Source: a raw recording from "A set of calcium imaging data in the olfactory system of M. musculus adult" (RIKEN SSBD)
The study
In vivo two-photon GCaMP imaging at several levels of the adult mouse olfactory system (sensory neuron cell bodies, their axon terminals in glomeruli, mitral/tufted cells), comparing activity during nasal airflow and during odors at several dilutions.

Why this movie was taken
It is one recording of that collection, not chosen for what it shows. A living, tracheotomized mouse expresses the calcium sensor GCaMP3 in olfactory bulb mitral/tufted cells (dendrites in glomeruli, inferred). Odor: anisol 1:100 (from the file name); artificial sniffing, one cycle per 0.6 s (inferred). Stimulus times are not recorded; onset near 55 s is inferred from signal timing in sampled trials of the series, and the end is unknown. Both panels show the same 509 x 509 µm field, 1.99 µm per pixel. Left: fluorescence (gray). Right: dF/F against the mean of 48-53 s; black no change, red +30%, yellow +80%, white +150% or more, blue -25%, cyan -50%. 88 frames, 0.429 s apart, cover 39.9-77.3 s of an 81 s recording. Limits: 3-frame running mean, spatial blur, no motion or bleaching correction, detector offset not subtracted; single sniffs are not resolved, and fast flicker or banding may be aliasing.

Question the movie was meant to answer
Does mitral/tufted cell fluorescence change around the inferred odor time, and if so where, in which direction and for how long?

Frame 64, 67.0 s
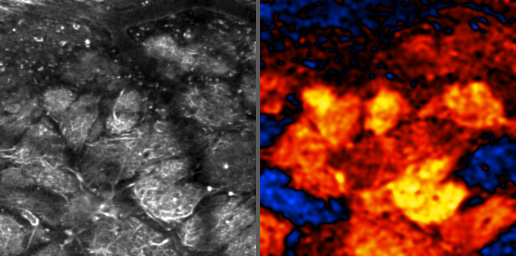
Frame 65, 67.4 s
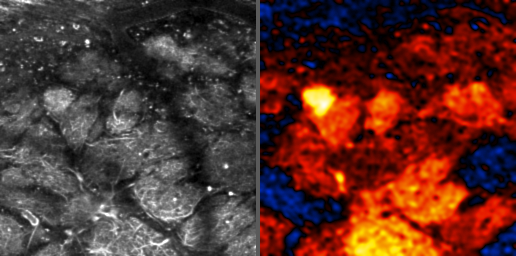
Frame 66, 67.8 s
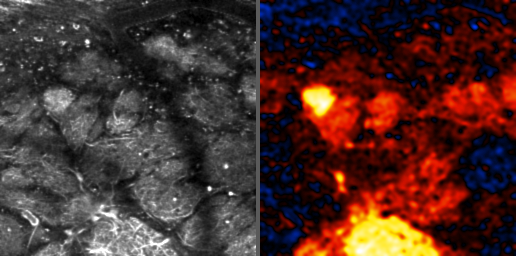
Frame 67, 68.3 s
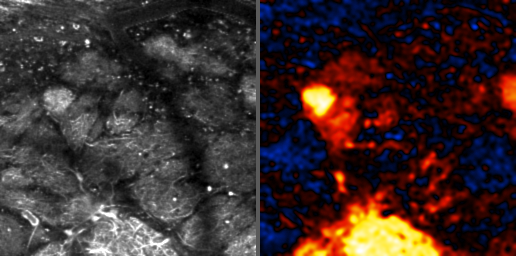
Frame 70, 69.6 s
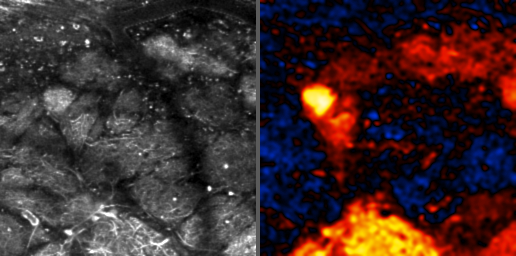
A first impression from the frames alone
Three glomeruli surge as the shared plateau collapses, one of them well above its own plateau. While most driven tufts lose their calcium in about 1.5 s, the edge glomerulus rises from about 17-25% to 105-130%, the small one from 70-90% to 100-125%, and the third from below 10% to 40-50%. The first two also brighten in raw fluorescence. They then decline on separate schedules, so one shared disinhibition signal is a poor fit. Candidates are sensory neurons recovering from depolarization-induced silencing as odor thins, rebound from inhibition, or receptors with delayed input. The edge glomerulus had peaked early and faded during the odor, which fits silencing by overdrive particularly well (inference). The notes say two other trials repeat the late surges.

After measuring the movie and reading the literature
A few smell-map spots surge when odor ends
In a mouse apparently smelling anisole for about 12 seconds, most active spots of the smell map go dark as the response ends, but 4 of 15 measured spots light up at that same moment, in all three trials recorded from this field; why is not known.

What cannot be settled comes first. Valve times are unknown, and no movie of this field with another odor duration, dilution, plain airflow or labelled sensory axons was available. The cause of the surges is untested, and that they follow odor end is inferred.

What is seen is solid. Most mitral/tufted (M/T) glomerular tufts brighten near 55 s, hold a plateau and go dark near 67.5 s. Of 15 regions measured, 4 instead rise by 28-68 points, 8 fall, 2 rise weakly and 1 does not change, with the same sorting in 3 of 3 trials. The edge glomerulus goes from 17-18% to 88-98%, the third from 3-4% to 44-53%, the small one from 61-68% to 110-117%. The fourth, missed by the reader, is a patch beside the edge glomerulus that responds by 5-8% at onset and 48-49% at the end. It is not spill, since its ratio to its neighbour changes fourfold; whether it is a glomerulus is unclear. Offset exceeds onset in three of the four; the small unit falls slightly short in every trial.

Raw fluorescence rises too, the image is still, and baseline variation is far smaller. Running averaging can blur timing by a frame but cannot create these rises. Tails last seconds, whereas ordinary glomeruli fall in 0.5-1.0 s. Decay differences are clear between the small and third units but overlap between edge and third by half-decay.

Several measurements go against easy readings. Surge and collapse start within the same one or two frames, so neither can be called the cause. Uniform disinhibition fits poorly: 47 of 56 suppressed tiles are still below baseline at 70-72 s. Silencing by overdrive suits the third unit, with matched peaks and near-silence between. It suits the reader's favourite, the edge unit, less well, because that keeps sniff-rate modulation during its plateau. Simple retracing of concentration does not explain units with an onset peak and no offset peak, or the nearly pure offset patch. The small unit was never below +61%, so rebound from inhibition is a poor account of it. Specific inhibitory wiring and a peripheral cause remain about equally likely.

The nearest work opened reports OFF responses in 2% of responding glomerular regions, with duration controls; M/T cells preferring concentration decrements are also known. What is left as new is narrow: M/T-labelled tufts in which a surge follows an odor plateau or near-silence, with slow tails. This is one field, probably one animal, one odor and one apparent duration, and the source paper could not be read.

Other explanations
1) Sensory neurons silenced by depolarization, recovering as odor thins (about 20%). For: third's matched peaks; long tails. Against: retained sniff-rate modulation in the edge unit, the case the reader favoured; e2's tiny onset. Needs axon imaging and dilutions: not run.
2) Receptor antagonism or inverse agonism being relieved (about 15%). Could fit e2; not tested.
3) Release of specific inhibition between or within glomeruli (about 35%). For: coincides with the collapse of many neighbours. Against one uniform signal: of 56 tiles suppressed in the plateau 7 exceed +10% at offset and 47 remain below zero at 70-72 s.
4) Intrinsic post-inhibitory rebound (about 10%). Against: small stands at +61-68% before surging, edge at +17-18%; tails of seconds.
5) Delayed input or fixed delay from onset (about 12%). Not excluded: all three trials appear to have one duration.
6) Airflow change at valve switching (about 5%). Against: the 0.664 Hz component persists after 70 s in TR and BR at 2.7-4.3%; flow was not measured.
7) Motion, focus, saturation, averaging or display artefact (under 3%).

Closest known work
PMC3578271 (opened), nearest. Mouse bulb in vivo: juxtaglomerular neurons and glomerular regions with OFF responses (2% of 91 responding glomerular regions; 3% of responding cells); three odor durations showed the response follows offset; some inhibited cells rebound. Same: glomerular calcium rise at odor end. Different: not M/T-specific; the passages read do not describe an odor plateau followed by a larger offset peak. Left as new: the M/T label, the mixed plateau-plus-surge shape, and the separate tails.
PMC6397952 (opened). M/T spiking selective for concentration decrements. Different: single units, concentration steps.
PMC8059884 (opened). Glutamate input to M/T dendrites includes onset transients and increases that return slowly after offset. Different: no offset surge in the passages read.
PMC7198493 (opened). Depolarization-induced silencing of olfactory receptor neurons, mainly with OMP loss; mechanism precedent only.
PMC3610170 (opened). M/T imaging; apparent offset responses from sniff bursts in awake mice. Different: sniffing here appears fixed.
PMC5890244, PMC8578712, PMC4585128, PMC7335155 (opened): no offset surge in the passages returned.

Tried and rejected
Motion: shift stable within about 0.15 px. Noise: surges of 28-68 points against baseline SD 1.7. Ratio or display artefact: gray brightens too. Averaging: the 3-frame mean smears by about one frame (0.43 s) each way; it cannot make a rise from a fall or tails of seconds, but it hides the order of surge and collapse. Excerpting: the file stops at 77.3 s, so the longest tails are cut off. Spill: e2 from edge, and edge modulation from the leading glomerulus, both rejected. Sensor decay: neighbours fall in 0.5-1.0 s. Single shared disinhibition: most suppressed tiles do not rebound. Sniff phase: attempted but unused, because the phase reference is almost silent after offset and the sniff signal is aliased. Not testable: fixed delay, concentration dependence, airflow-only control. Ten searches used; the next was refused.

